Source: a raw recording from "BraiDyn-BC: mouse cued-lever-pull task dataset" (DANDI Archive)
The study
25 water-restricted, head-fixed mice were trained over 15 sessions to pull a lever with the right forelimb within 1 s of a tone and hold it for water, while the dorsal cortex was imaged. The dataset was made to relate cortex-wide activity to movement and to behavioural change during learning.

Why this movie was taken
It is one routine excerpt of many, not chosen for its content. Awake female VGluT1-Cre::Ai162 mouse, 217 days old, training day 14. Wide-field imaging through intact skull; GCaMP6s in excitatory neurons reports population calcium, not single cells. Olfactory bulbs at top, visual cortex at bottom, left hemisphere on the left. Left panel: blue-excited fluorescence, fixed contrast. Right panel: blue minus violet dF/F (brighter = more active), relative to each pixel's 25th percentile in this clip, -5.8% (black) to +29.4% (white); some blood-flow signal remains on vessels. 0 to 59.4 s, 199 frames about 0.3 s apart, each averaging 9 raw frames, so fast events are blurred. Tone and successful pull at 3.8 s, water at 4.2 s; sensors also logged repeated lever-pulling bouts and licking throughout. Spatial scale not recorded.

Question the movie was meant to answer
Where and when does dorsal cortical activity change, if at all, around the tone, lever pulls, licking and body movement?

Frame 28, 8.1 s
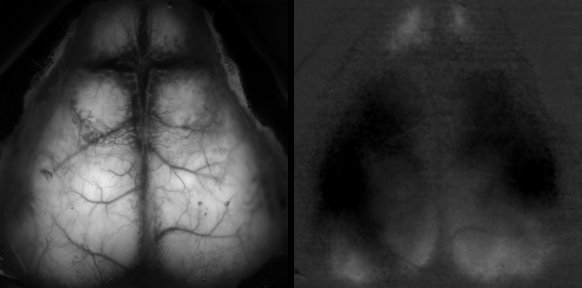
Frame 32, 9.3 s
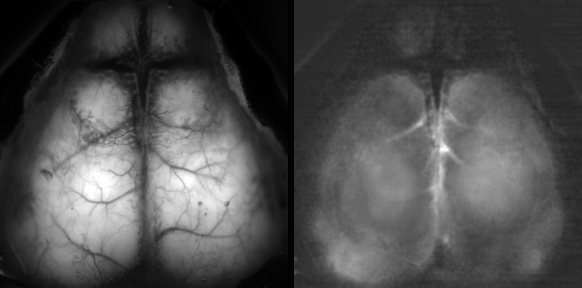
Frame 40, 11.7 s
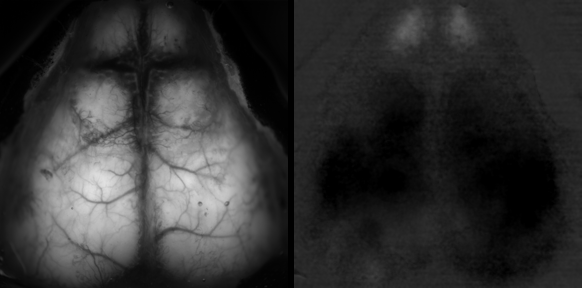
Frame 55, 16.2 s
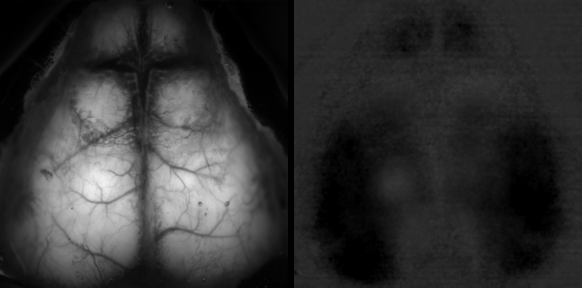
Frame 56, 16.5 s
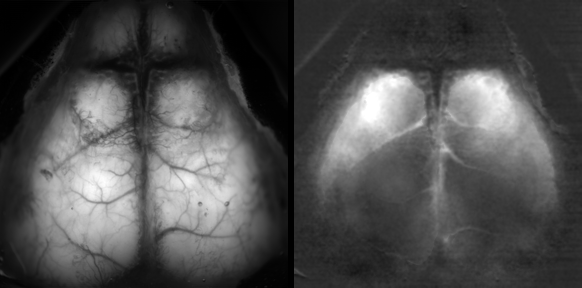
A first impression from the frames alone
The limb-cortex peak follows the end of the pull more closely than its start. Frames plus logged times: the foci or the left focus peak at 27.9, 31.8, 43.2, 47.4 and 58.2 to 58.5 s, about 0.5 to 0.8 s after pulls ending at 27.3, 31.3, 42.7, 46.9 and 57.7 s. The lag from pull onset to the same peaks varies from about 0.9 to 2.3 s. In the rewarded pull the peak at 6.3 to 6.9 s also falls near the end at 6.8 s, more than 2 s after onset. Inference: lever release, paw return or touch feedback may drive limb cortex more than the pull command does. A slow indicator integrating sustained drive would also peak late, but frontal cortex with the same indicator peaks at onset. Exception: at 9.6 s the peak lies inside the pull.

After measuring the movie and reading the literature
Limb cortex stays active throughout lever pulls
In 24 of 24 longer pull bouts in three one-minute clips of one mouse, the left limb area of the cortex was more active during the bout than shortly after it, but in only 4 of those 24 did activity rise around release, so letting go is not shown to drive the late peak.

Two things first. The decisive test, full-rate imaging with the lever trace and paw video, cannot be run here. And the test that can be run came out against the headline: only 4 of 16 left limb peaks in this movie fall 0.4-0.9 s after the pull ends, and 3 of 44 in the four other task movies.

The first reader's five late crests are real but are a favourable selection. Over all 16 pulls the left patch peaks 0.96 s after onset (SD 0.60) and 0.11 s before the end (SD 0.54). That is close to a tie; the robust spread favours onset, and dropping one or a few pulls flips the answer.

A weaker relation survives in part. With the cortex-wide mean removed, longer pulls have later limb peaks in this movie, and this does not depend on how the search window is set. The left patch repeats it in two of four other task movies; one is weak and one fails. It is nearly absent in the uncorrected blue panel, so blood-flow correction and subtraction may contribute.

What is best supported is plainer. In 24 of 24 longer bouts in three clips of this mouse, approximate deconvolution gives more left limb drive during the held part than shortly after it; frontal cortex does so in 17 of 24, with small differences. Drive around release exceeds the held level in only 4 of 24. In this movie limb cortex peaks later than frontal cortex in 13 of 16 pulls and never earlier. A slow indicator summing drive that lasts the pull reproduces the mean timing, though not its scatter.

Several results go against a clean story. Frontal decay also lengthens with long bouts, onset alone fits the left patch almost as well as onset plus duration, and my test for an added release response would miss a modest one. The crest at 58.2 s follows what looks like a new movement, with frontal and midline-vessel signals jumping again at 57.6-57.9 s. Licking overlaps most pulls and cannot be separated.

Seen: prolonged limb activity and briefer frontal activity. Untested: what drives it, and whether the patches are exactly forelimb cortex. The group counted is one mouse for the main count, three mice for the rest.

The source paper already states that secondary motor cortex recovers quickly while primary motor and somatosensory cortex stay raised, and earlier work on forelimb S1 found some sustained holding responses and rarely strong release responses. I found no release-aligned analysis of these recordings, but this movie gives little reason to expect a release-driven peak.

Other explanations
1. Release, paw return or touch drives the peak. For: the left focus rises after the end in some pulls, strongly at 42.7 and 57.7 s. Against: 9 of 16 peaks precede the end; drive around release exceeds held drive in 4 of 24 bouts; end terms add nothing in main. Main driver about 8%; small added part about 20%.

2. Fixed latency after onset plus a slow indicator. For: tight MAD of 0.15 s, tighter for short pulls, blue panel favours it, onset-only fit nearly as good. Against: lag and half-fall lengthen with duration in main. About 20%.

3. Merged bouts. At 57.6-57.9 s frontal (4.3 to 10.5) and midline-vessel (6.8 to 23.3) signals jump again, as at onsets, just before the 58.2 s crest. Likely for that one bout (about 65%); not tested for others.

4. Licking, arousal, reward. Licking overlaps most pulls (record); bulb and visual cortex rise late in pulls. Inseparable here; about 20% as a contributor.

5. Correction or blood-flow effect. Vessels flash at onsets and the duration dependence is nearly absent in the blue panel. The foci themselves are broad, off-vessel and visible in blue. About 5% for the foci; perhaps 25% as a contributor to the duration dependence.

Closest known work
Nearest: PMC12307678 (opened; source paper). Same: frontal signal returns fast, primary motor and limb somatosensory stay up. Differs: onset-aligned, one session. Left as new: only a small per-pull description of held against after-release drive; no new mechanism.

PMC10097678 (opened in part). Mouse forelimb S1, passive displacement: mostly phasic, occasionally sustained while held; release responses rarely greater than movement responses. Differs: passive, single cells.

PMC9732016 (opened in part). Corticospinal photometry in lever press: M1 spans pushing and release; S1 returns to baseline just before pressing. Differs: layer 5B subset, S1 timing opposite to a late peak.

PMC9671502 (opened in part). Wide-field lever pulls; limb cortex informative before the pull. Differs: pre-movement.

PMC4043846 (opened in part). Rat forelimb motor areas during push, hold and pull; electrophysiology.

PMC10601372 (opened in part). Pull-and-hold in layer 5 motor cortex; release not treated in passages read.

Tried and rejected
Sub-frame interpolation and 14 ROI variants (onset MAD smaller in 13, end smaller in 1; end SD smaller in 8) gave no clear winner. Bootstrap over five movies: left slope 0.51 (CI 0.26 to 0.74), SD difference 0.01 (CI -0.54 to 0.58); right favours onset; both leveraged by 4-7 s merged bouts. The end-tied search window was replaced by an untied one, which weakened 799 and failed 692. Deconvolution decays of 0.6, 1.0 and 1.5 s gave the same shape. P values are uncorrected.

Could processing have made it? Averaging 9 raw frames blurs timing by about 0.15 s; this cannot make the sustained level but can hide a brief release transient. The per-pixel baseline and fixed display scale do not move peaks. Blue-minus-violet correction and mean subtraction do: the duration dependence is weak in blue alone. The excerpt has few pulls over 2 s, so slopes lean on them; bouts may be merged.

